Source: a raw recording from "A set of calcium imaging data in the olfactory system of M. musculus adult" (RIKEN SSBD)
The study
In vivo two-photon GCaMP imaging of the adult mouse olfactory system, from sensory neuron cell bodies and their axon terminals to mitral/tufted cell dendrites and cell bodies. The collection compares activity during nasal airflow (natural breathing, artificial sniffing or continuous flow) and during odors at several dilutions.

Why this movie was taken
It is one trial of a series that also includes odor trials; here the stimulus is an increase in nasal airflow (rates unknown), not an odor. The field is olfactory bulb glomeruli; that the signal comes from mitral/tufted dendrites is inferred, and the GCaMP variant is not recorded. Artificial sniffing, about one cycle per 0.6 s (inferred). Stimulus times are not recorded; onset near 43 s is inferred from other sampled trials, and the offset is unknown. Both panels show the same 441 x 24 µm strip, 0.66 µm per pixel. Top: gray fluorescence, lightly smoothed. Bottom: dF/F against the mean of 36-41 s, blurred 4 µm: black no change, red +30%, yellow +80%, white +150% or more, blue -25%, cyan -50%. 275 frames, 0.102 s apart, each the mean of 3 scans, covering 36.0-63.9 s of a 70 s recording. Detector offset is not subtracted, so dF/F sizes are approximate; without motion or bleaching correction, shifts or drift can look like signal. No breathing trace or glomerulus outlines are given.

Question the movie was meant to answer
Does fluorescence in this strip change when nasal airflow is increased, and if so where, when and in what direction?

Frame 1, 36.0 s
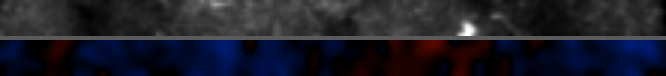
This strip crosses the glomerular layer of the olfactory bulb, where axons of sensory neurons sharing one odorant receptor converge and release glutamate onto the apical dendritic tufts of mitral and tufted cells. GCaMP, probably in those tufts, reports calcium entering with spikes and synaptic input. Broad patches of diffuse fluorescence, separated by dimmer gaps, fit neuropil of several neighbouring glomeruli, though their borders cannot be drawn with certainty. One compact, very bright body with a thin curved process nearby may be a tufted or other juxtaglomerular cell, or a thick dendrite; brightness alone does not show that it is active.

Airflow can itself be a stimulus: in other work many olfactory sensory neurons respond to mechanical pressure as well as odor, so sniffing can drive glomeruli rhythmically. Periglomerular and short-axon cells can counter that drive with inhibition, so stronger flow could raise or lower tuft calcium, differently in each glomerulus.

The bulb is now in its pre-step state, presumably under ongoing artificial sniffing. Calcium sits slightly below its baseline mean over much of the strip and slightly above it in the tissue around and beside the bright body. These modest differences probably reflect sniff-phase or spontaneous fluctuation plus noise, and one frame cannot separate them.

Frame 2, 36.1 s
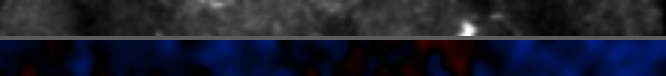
The glomeruli stay in their pre-step state, and no tuft shows a clear calcium event over this tenth of a second. The tissue beside the bright body remains at or just above its baseline mean, though less extensively than before, while most neuropil, including that beyond the thin process, sits modestly below it.

The largest change is beyond that process, where the dim stretch slips from just under baseline to about 7% below it, and the brighter neuropil farther out sinks with it by a few percent, to about 9% below. A drop shared by dim and bright tissue over some 100 µm is less like photon noise than an isolated dark patch would be. It could be tufts there losing calcium together between sniffs, since fast GCaMP variants decay within one or two hundred milliseconds, or a slight movement of the tissue.

The interval covers only about a sixth of the inferred sniff cycle. A shared dip between sniffs remains possible, but only its return at the sniff period would support rhythmic airflow drive.

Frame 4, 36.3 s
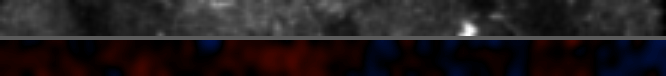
Calcium rises together across a broad stretch of glomerular neuropil, from modestly below its baseline mean to modestly above it. The change builds over two successive samples and is clearest in the brighter patches away from the compact bright body. Tissue beside that body, elevated before, drifts back to around baseline, and neuropil at the far end beyond the thin process recovers but stays mostly just below it.

A rise spread over about 0.2 s in several patches suits the start of a sniff-locked response, in which an inhalation probably synchronises sensory input to many tufts. This makes the shared dip more plausible, though not yet a rhythm. Different lags or receptor inputs could explain the uneven pattern.

The dim tissue past the process rises too, so a slight shift in focal depth with breathing or pulse remains a real alternative. The inferred flow step is still several seconds away, so this is background activity at most.

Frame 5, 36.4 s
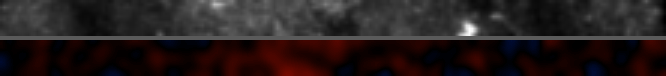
Calcium keeps rising in the middle of the strip for a third successive sample, and the rise now concentrates there: the neuropil beside the middle dim gap climbs to roughly 5-10% above its baseline mean, while neuropil farther from the bright body levels off or slips back. The strongest stretch is some 60-70 µm long, about the scale of a mouse glomerulus (median effective diameter near 78 µm [PMC12686850]), so tufts sharing one sensory input may be receiving more drive than their neighbours. Calcium still accumulating after the input began would also suit GCaMP's slow kinetics.

Neuropil near the bright body and beyond the thin process recovers to around baseline or just above it. It lags the middle by about a sample, which could reflect later sensory input or simply noise.

The uneven pattern argues against a uniform change in illumination, but not against tissue movement, since part of the dim gap rises too. A fall and a repeat at the sniff period are still needed to show rhythmic drive.

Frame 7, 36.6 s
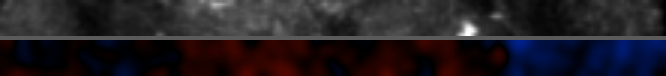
The glomeruli now diverge. Tuft calcium in the middle neuropil stops rising and holds about 5% above its baseline mean, and this mild elevation reaches almost to the bright body. Past the thin process, over roughly 100 µm, the signal falls within two samples from near baseline to about 5% below, 10% in places. The neuropil at the opposite end slips back to around baseline.

A pause in the middle fits drive from one inhalation beginning to wane, with GCaMP's decay holding the signal up. The far-end fall could be tufts in another glomerulus leaving their excited phase, or periglomerular inhibition lowering their calcium. It takes in the dim stretch past the process and the brighter neuropil almost alike and stops at a sharp edge, which suits either a glomerular border or a local movement or blood-vessel shadow; one dip cannot decide. Recurrence about 0.6 s later would suggest a link to sniffing, but would not by itself exclude breathing-related motion.

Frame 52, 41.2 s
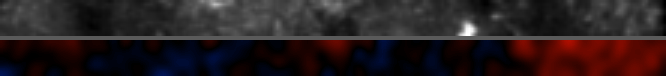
The glomeruli have kept their pre-step state. Nothing lasting has changed, but the neuropil beyond the thin process proves to be rhythmically modulated, peaking about every 0.6 s. In the latest cycle it sinks to roughly 10% below its baseline mean near 40.9 s, then climbs to about 10% above it by 41.2 s; the largest cycle reached about 17% at 38.1 s. Its earlier low was therefore probably the trough of a recurring swing. The period matches the inferred sniff, so each airflow cycle could be driving sensory axons and calcium entry into these tufts.

The middle neuropil now hovers around or slightly below baseline and follows the same rhythm at about a third of the size, perhaps because its receptor input is less flow-sensitive. The band between the middle dim gap and the bright body swings just as weakly but peaks about 0.2 s later, as if its tufts prefer a later sniff phase.

The far-end signal falls about as fast as it rises, which a fast GCaMP allows (GCaMP6f decays in about 150 ms in cortical neurons [PMC7378796]). Focal movement is a weak explanation: in an odor trial of this same strip the far-end swing nearly vanishes during the odor while its neighbours keep pulsing.

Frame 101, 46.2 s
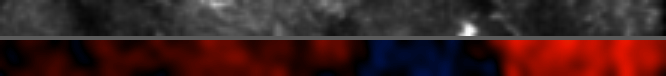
The glomeruli have moved into a new, spatially divided state. It begins abruptly at about 44.0 s, roughly 1 s after the inferred flow step. Within 0.2 s tuft calcium jumps to about 40% above baseline beyond the thin process and to 15-20% across nearly all neuropil from the opposite end to the middle dim gap. Stronger flow probably recruits sensory axons of many receptor types at once. The thin process brightens too without changing shape, so it may be a dendrite sharing that drive.

At the far end each sniff now peaks at 40-48% and falls only to about 20%. The swing is nearly doubled and rides on a raised floor, as expected if decay is too slow to clear calcium between larger responses. The opposite end fades first, to about 5-10% by 46.0 s, while the middle holds near 15%, so inputs seem to adapt at different rates.

Between the middle dim gap and the bright body, about 90 µm of neuropil takes no part. It stays 2-5% below baseline, hardly lower than just before the rise: its tufts may lack flow-sensitive input, or inhibition may cancel it. Sharp, glomerulus-scale borders and unchanged fine structure through the onset argue against a focal shift.

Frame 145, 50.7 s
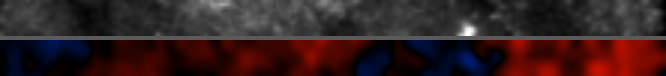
The glomeruli are adapting to the stronger flow, or the flow has already eased. Tufts beyond the thin process lose their raised floor over about seven sniffs: each cycle now peaks near 20% above baseline, down from about 40% at 46.0 s, and falls to within a few percent of it. Calcium from successive sniffs therefore sums much less, probably because sensory neurons adapt or periglomerular GABA reduces glutamate release from their terminals; in other work, blocking GABA-B receptors enlarges sniff-linked glutamate signals on mitral cell dendrites [PMC8578712].

The brighter neuropil there now stays higher than the dim stretch, including at the trough, and keeps its fine structure while the sniff-rate swing goes on, which favours real tuft calcium over focal movement.

The middle neuropil stays raised by roughly 5-15%, while the opposite end has slipped from slightly above baseline to a few percent below. The band before the bright body still hovers within a few percent of baseline and peaks about 0.2 s later than the far end. Its level has barely changed while its neighbours rose and adapted, so it gives no clear sign of inhibition building or waning; slow drift or blood-volume change could shape such small differences.

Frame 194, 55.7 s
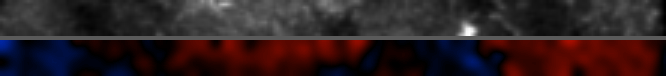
The glomeruli have largely settled into an adapted state and remain close to where they were 5 s ago. Tufts beyond the thin process still follow a 0.6 s cycle, falling to around baseline near 55.2-55.3 s and peaking near 17% above it at 55.6 s. That swing remains about half as large again as before the presumed flow step, with higher peaks and troughs only slightly raised. Little summed calcium therefore remains, but each sniff still drives these tufts harder than at rest, which suits flow that is still elevated and partly offset by sensory adaptation or presynaptic inhibition.

The middle neuropil still rises to about 8% above baseline at its peak, over a narrower stretch. The opposite end sinks further, to roughly 5% below baseline, and slight dimming spreads into adjoining neuropil at the trough. Lateral inhibition could lower calcium there, but the slow decline equally suits bleaching or gradual focal drift, although uniform bleaching would not spare the middle.

The band before the bright body dips slightly while the far end rises and recovers as it falls, keeping its lag of about 0.2 s, so a single brightness artifact cannot explain both.

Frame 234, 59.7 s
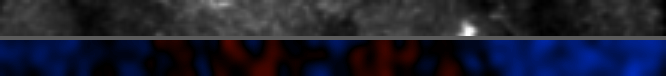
The far-end response collapses, as if airflow drive fell at about 56 s, although the offset is unrecorded. Tufts beyond the thin process peak at about 17% above baseline at 55.6 s, 8% at 56.2 s, near baseline at 56.8 s and below it from 57.4 s, then sink to about 17% below by 58.3 s. They now stay below baseline through the whole cycle, about 12% down on average, and the swing is smaller than before the presumed step. This suggests weaker sensory input, perhaps with lingering receptor adaptation or presynaptic inhibition. In an odor trial of this strip these tufts abruptly recover from odor suppression at about 55.6 s, so stimuli in the series may end near then.

The band before the bright body drifts the other way, from just below baseline to about 5% above. Its sniff-rate swing rides on that, peaking at 7-9% near 58.6 and 59.3 s and returning to baseline by 59.6 s. Less lateral inhibition, or a later sniff-phase drive, could explain this. The middle loses its elevation, while the opposite end stays 6-10% below.

Bleaching may deepen the undershoot but cannot raise the band; gradual focal drift could still contribute to both.

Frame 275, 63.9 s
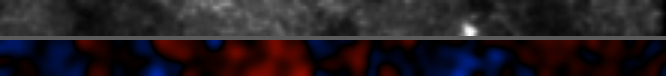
The far-end tufts are recovering, unevenly, from their undershoot. Their cycle average rises from about 12% below baseline until 60.6 s to about 5% below by 62 s, dips again near 63 s and ends about 7% below. In the last cycle the signal sinks to about 10% below near 63.6-63.7 s, then climbs just above baseline by 63.9 s, within its pre-step range. Recovery suits sensory neurons regaining sensitivity or presynaptic inhibition fading after flow fell, and argues against bleaching as the main cause of the undershoot.

The tissue itself shifts at about 62.2-62.5 s: the fine structure of the neuropil changes across the strip and stays changed, so the imaged plane has probably moved. Lasting small bright and dark spots in the band and middle after that need not be calcium, though the first far-end recovery came before it.

The band before the bright body peaks near 6% above baseline at 63.6 s and slips to just below it as the far end rises. It still follows the far end by about 0.2 s, a third of a cycle, as it did before the step, so different sniff-phase preference fits better than alternating inhibition. The middle rises with the far end to about 6%, while the opposite end stays mostly below baseline.

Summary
In glomeruli, sensory axons sharing one odorant receptor excite mitral/tufted dendritic tufts, and local interneurons restrain both. Airflow alone can drive this circuit, probably in part because many sensory neurons also sense pressure [PMC7378796]. GCaMP, probably in the tufts, reports the resulting calcium.

Before the step (36-44 s), neuropil beyond the thin process swung around baseline every 0.6 s, matching the inferred sniff. At about 44.0 s its signal jumped within two samples, and all neuropil from the opposite end to the middle dim gap rose with it, less strongly. Far-end sniff peaks reached 40-48% with troughs near 20%, probably as calcium from larger responses summed. The floor sank and the peaks shrank to about 20% by 50-55 s, consistent with sensory adaptation or presynaptic inhibition. From about 56 s the sniff peaks collapsed, and from 57 to 61 s the signal stayed below baseline with a weaker rhythm before partly recovering.

The opposite end lost its rise within about 3 s and drifted below baseline; the middle stayed modestly raised until about 56 s. The band before the bright body took no part in the rise and drifted about 5% above baseline late on. Slow focal drift, and a tissue shift near 62.2-62.5 s, limit the reading of small late changes.

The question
Largely yes. Fluorescence rises abruptly at about 44.0 s in two stretches separated by an unresponsive band of about 90 µm. The far end (over 100 µm) rises most, to 40-48% at sniff peaks between 44.2 and 45.4 s. The opposite end and middle reach 15-25%. The far-end rise decays to about 20% peaks, ends near 56-57 s, and is followed by an undershoot averaging about 12% until about 61 s. The band changes by no more than a few percent at onset, so the response is regional and its first sign is positive.

Attribution to airflow is less certain: the step time is only inferred (near 43 s, about 1 s before the rise), the offset is unknown, and this is one trial. Movement is an unlikely cause of the main rise, since fine structure is unchanged through the onset.

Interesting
1. Flow and odor push the same tufts in opposite directions. Flow raises the far end and nearly doubles its sniff swing; in a benzaldehyde trial of the same strip the far end falls by about 20% and its rhythm nearly vanishes, while neighbours keep pulsing. The rhythm is therefore probably neural rather than movement, and odor-driven inhibition may override flow drive there. Fairly sure of the pattern, less of the mechanism. Test: combine flow steps with odor while imaging sensory terminals and tufts.

2. Undershoot. The far-end signal stays below baseline for about 4 s, then partly recovers, so bleaching is not the main cause. Lingering presynaptic inhibition or receptor adaptation could explain it; moderately sure, since drift or blood volume could too. Test: repeat with a logged flow offset, imaging sensory terminals, with and without GABA-B blockade.

3. A late-phase neighbour. The band before the bright body pulses at the sniff rate but peaks about 0.2 s after the far end, before, during and after the flow response and in the odor trial too. A stable later sniff phase fits better than suppression by its neighbour; moderate confidence. Test: average many trials by recorded sniff phase, then silence short-axon cells.

